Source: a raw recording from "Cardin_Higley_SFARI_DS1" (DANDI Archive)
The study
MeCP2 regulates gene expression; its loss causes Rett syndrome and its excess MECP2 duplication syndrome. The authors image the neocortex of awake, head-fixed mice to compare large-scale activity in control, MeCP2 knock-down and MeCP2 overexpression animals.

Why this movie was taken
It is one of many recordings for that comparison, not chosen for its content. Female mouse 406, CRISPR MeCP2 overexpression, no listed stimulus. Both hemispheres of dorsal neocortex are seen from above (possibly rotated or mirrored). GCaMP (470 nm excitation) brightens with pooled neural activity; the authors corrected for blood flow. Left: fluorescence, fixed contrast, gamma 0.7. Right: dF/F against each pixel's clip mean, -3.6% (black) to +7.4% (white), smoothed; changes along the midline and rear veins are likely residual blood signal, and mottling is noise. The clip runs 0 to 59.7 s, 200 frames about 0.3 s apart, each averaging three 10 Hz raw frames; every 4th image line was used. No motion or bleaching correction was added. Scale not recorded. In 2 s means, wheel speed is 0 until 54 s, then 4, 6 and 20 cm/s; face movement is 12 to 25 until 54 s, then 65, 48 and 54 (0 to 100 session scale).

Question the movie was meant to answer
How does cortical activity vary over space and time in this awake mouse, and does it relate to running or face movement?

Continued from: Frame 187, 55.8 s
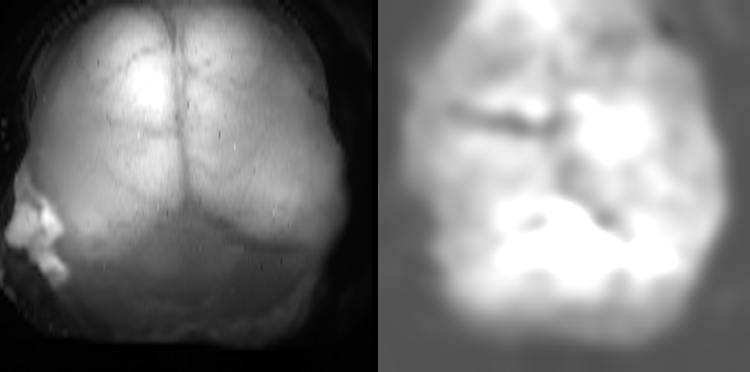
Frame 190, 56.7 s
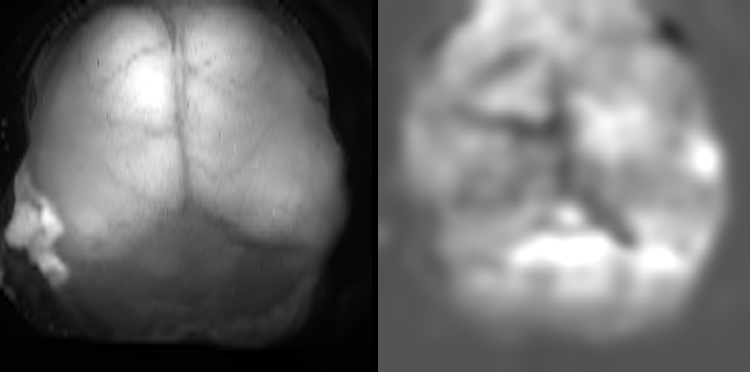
The cortex's movement-linked surge recedes without returning to the quiet state, and the shared rise fades into distinct local responses. By 56.1 s most of both hemispheres has dropped while staying above the mean, and the one-sided medial patch, probably limb somatosensory and motor cortex, has shrunk. The patch keeps fading but remains stronger than its surroundings at 56.7 s. An initial burst of arousal-linked drive may be waning while stepping continues to engage limb circuits; wheel speed averages 6 cm/s after 56 s.

A small spot at the lateral margin of the same hemisphere brightens from 56.4 s and saturates by 56.7 s. Auditory cortex is one guess, since running depolarises it in other mice (PMC5883328), but the spot's edge position and lack of an equal partner make motion plausible too.

The crossing vein and midline sinus stay about 2 to 3% darker than their flanks, a contrast that appeared with the surge and does not grow as cortex declines. Added blood absorption or slight displacement could cause it. Either hides cortical signal beneath these vessels, but the decline also covers cortex well away from them, so vein darkening alone does not explain it.

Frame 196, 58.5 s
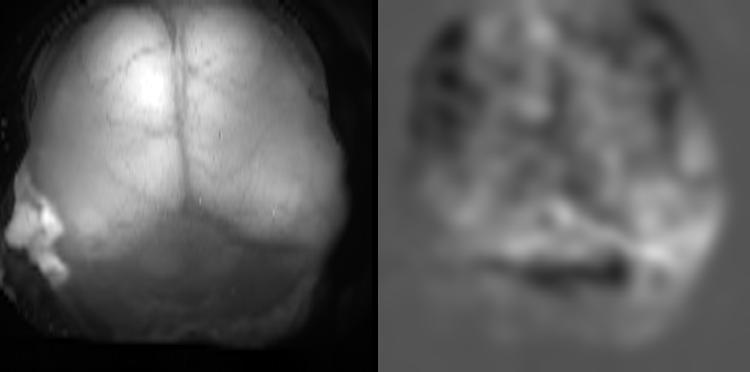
The cortex's movement-linked surge keeps fading as the mouse runs faster, so activity does not simply scale with wheel speed, which averages 20 cm/s after 58 s. The decline is stepped: cortex holds about 3% above its mean from 57.0 to 57.6 s, then loses about 1% by 57.9 s and another 1% by 58.5 s. By 57.6 s the one-sided limb patch is only slightly above its surroundings, and it then largely blends in. The frontolateral margins sink below their mean, one from about 58 s and the other, less deeply, by 58.5 s, while posterolateral cortex on one side, possibly visual, stays raised.

An onset burst of arousal-linked drive may be adapting, with running-related input persisting in posterior cortex. In other mice, running also widens cortical arteries (PMC7556878), so residual blood absorption could deepen the frontolateral fall.

Tissue behind the cortex turns from saturated to a sharp dark band, and part of the rear vein switches from dark to bright. The edge pattern expected from displacement weakens over these seconds while changes along the veins persist, so changing blood content is at least as likely there.

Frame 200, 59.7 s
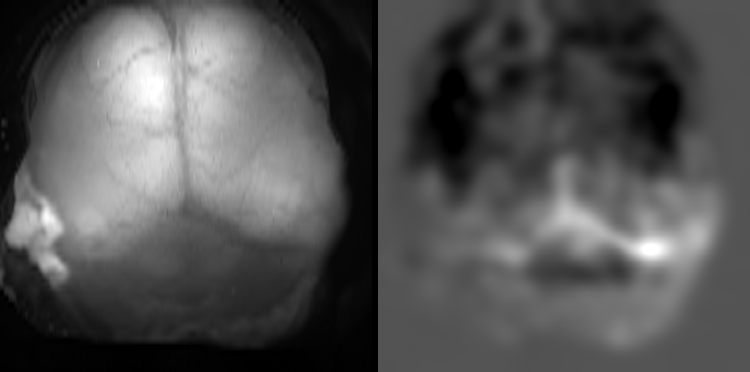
The cortex ends the clip split front to back while the mouse runs: frontal and lateral areas keep sinking, while medial posterior cortex and one side's posterolateral cortex stay modestly above their mean. The fall deepens over about a second. By 59.7 s lateral patches in both hemispheres reach the bottom of the dF/F scale, making the earlier one-sided loss nearly symmetrical, and the limb patch has disappeared. Waning onset drive, which I proposed at 58.5 s, does not by itself explain a drop this far below average. Running could suppress some somatosensory neurons, since it hyperpolarises whisker barrel cortex in other mice (PMC5883328), but widening vessels that absorb more light, incompletely corrected, would fit the smooth decline at least as well.

Running-related input may sustain posterior, possibly visual, cortex. However, the brightest signal follows the posterior midline sinus and rear veins, saturating at one lateral spot. It no longer has the edge pattern of displacement, and large midline and meningeal veins lose blood soon after running starts in other mice (PMC11931294), so it is probably vascular. Activity thus changes most clearly around movement onset; these last seconds are the least certain neurally.

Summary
Neurons in the two hemispheres' dorsal cortex are linked by callosal and thalamic connections and bathed in arousal-linked acetylcholine and noradrenaline. GCaMP reports their pooled calcium, smoothing fast spiking.

From 0 to 54 s the wheel was still, yet both hemispheres swung together between low and high phases, about every two seconds, with deep troughs at 2.4, 9.6, 13.2, 15.9, 34.5, 42.9 and 48.6 s. Some rises were almost simultaneous (21.9, 49.2 s), which suggests shared drive. Within these swings, frontal, anterolateral and medial posterior areas often went out of step: retrosplenial cortex tended to rise and fall about 0.3 s before frontal cortex, as near 17, 35 and 51 s.

At 53.7 s, as or just before movement began, cortex rose beyond its quiet range. Nearly all of it climbed further, and a one-sided patch, probably limb somatosensory and motor cortex, peaked at 55.5 to 55.8 s. The surge then faded in steps. By 59.7 s frontolateral cortex was far below its mean while posterior signal stayed raised, mostly along vessels.

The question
The movie answers this partly. It shows clearly that cortical activity varies during quiet wakefulness as bilateral swings, with front-to-back and midline-to-lateral contrasts whose order changes (10.2 to 11.4, 14.7 to 17.1, 39.3 to 41.1, 48.3 to 50.4 s). With the wheel at zero, running cannot cause these; small face movements might.

The strongest high state (53.7 to 55.8 s) accompanies the rise in wheel and face movement. Its first step falls in the last 2 s average with the wheel at zero, so it did not follow sustained running; in other mice, cholinergic and noradrenergic axons also become active before walking (PMC10238096). The signal then fell as running sped up, so it does not simply follow speed. Two-second behaviour averages, a single bout, and residual blood and motion signals prevent separating face from running or establishing exactly what came first. One animal cannot show a MeCP2 effect.

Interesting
1. Paired frontal patches, probably secondary motor cortex, outlasted posterior areas during most falls (for example about 9, 15, 36 and 50.1 s), sometimes brightening, and often rejoined late. Separate thalamic or recurrent input, or a shared drive arriving later, could explain this. I am moderately sure of the pattern, though frontal cortex fell first near 29, 39, 46.5 and 48.3 s. Lagged correlations over whole sessions, then silencing motor thalamus, would test this.

2. The medial patch at movement onset was strongly one-sided and brief. Limb sensorimotor cortex depolarises with running in other mice (PMC5883328), and in a control mouse's clip similar patches appeared on both sides at a running onset. The one-sidedness could reflect which limbs stepped first. I have low to moderate confidence, because a crossing vein partly hides the matching site. Paw tracking over many bouts, with a calcium-independent reference channel, would test it.

3. Frontolateral cortex fell far below its mean on both sides as running continued (58.5 to 59.7 s), while the midline sinus and rear veins brightened. Running could suppress neurons there, as it hyperpolarises whisker barrel cortex in other mice (PMC5883328), but vessel widening is at least as likely, so neural confidence is low. Two-photon imaging or electrode recordings during running, alongside haemoglobin imaging, would separate these.

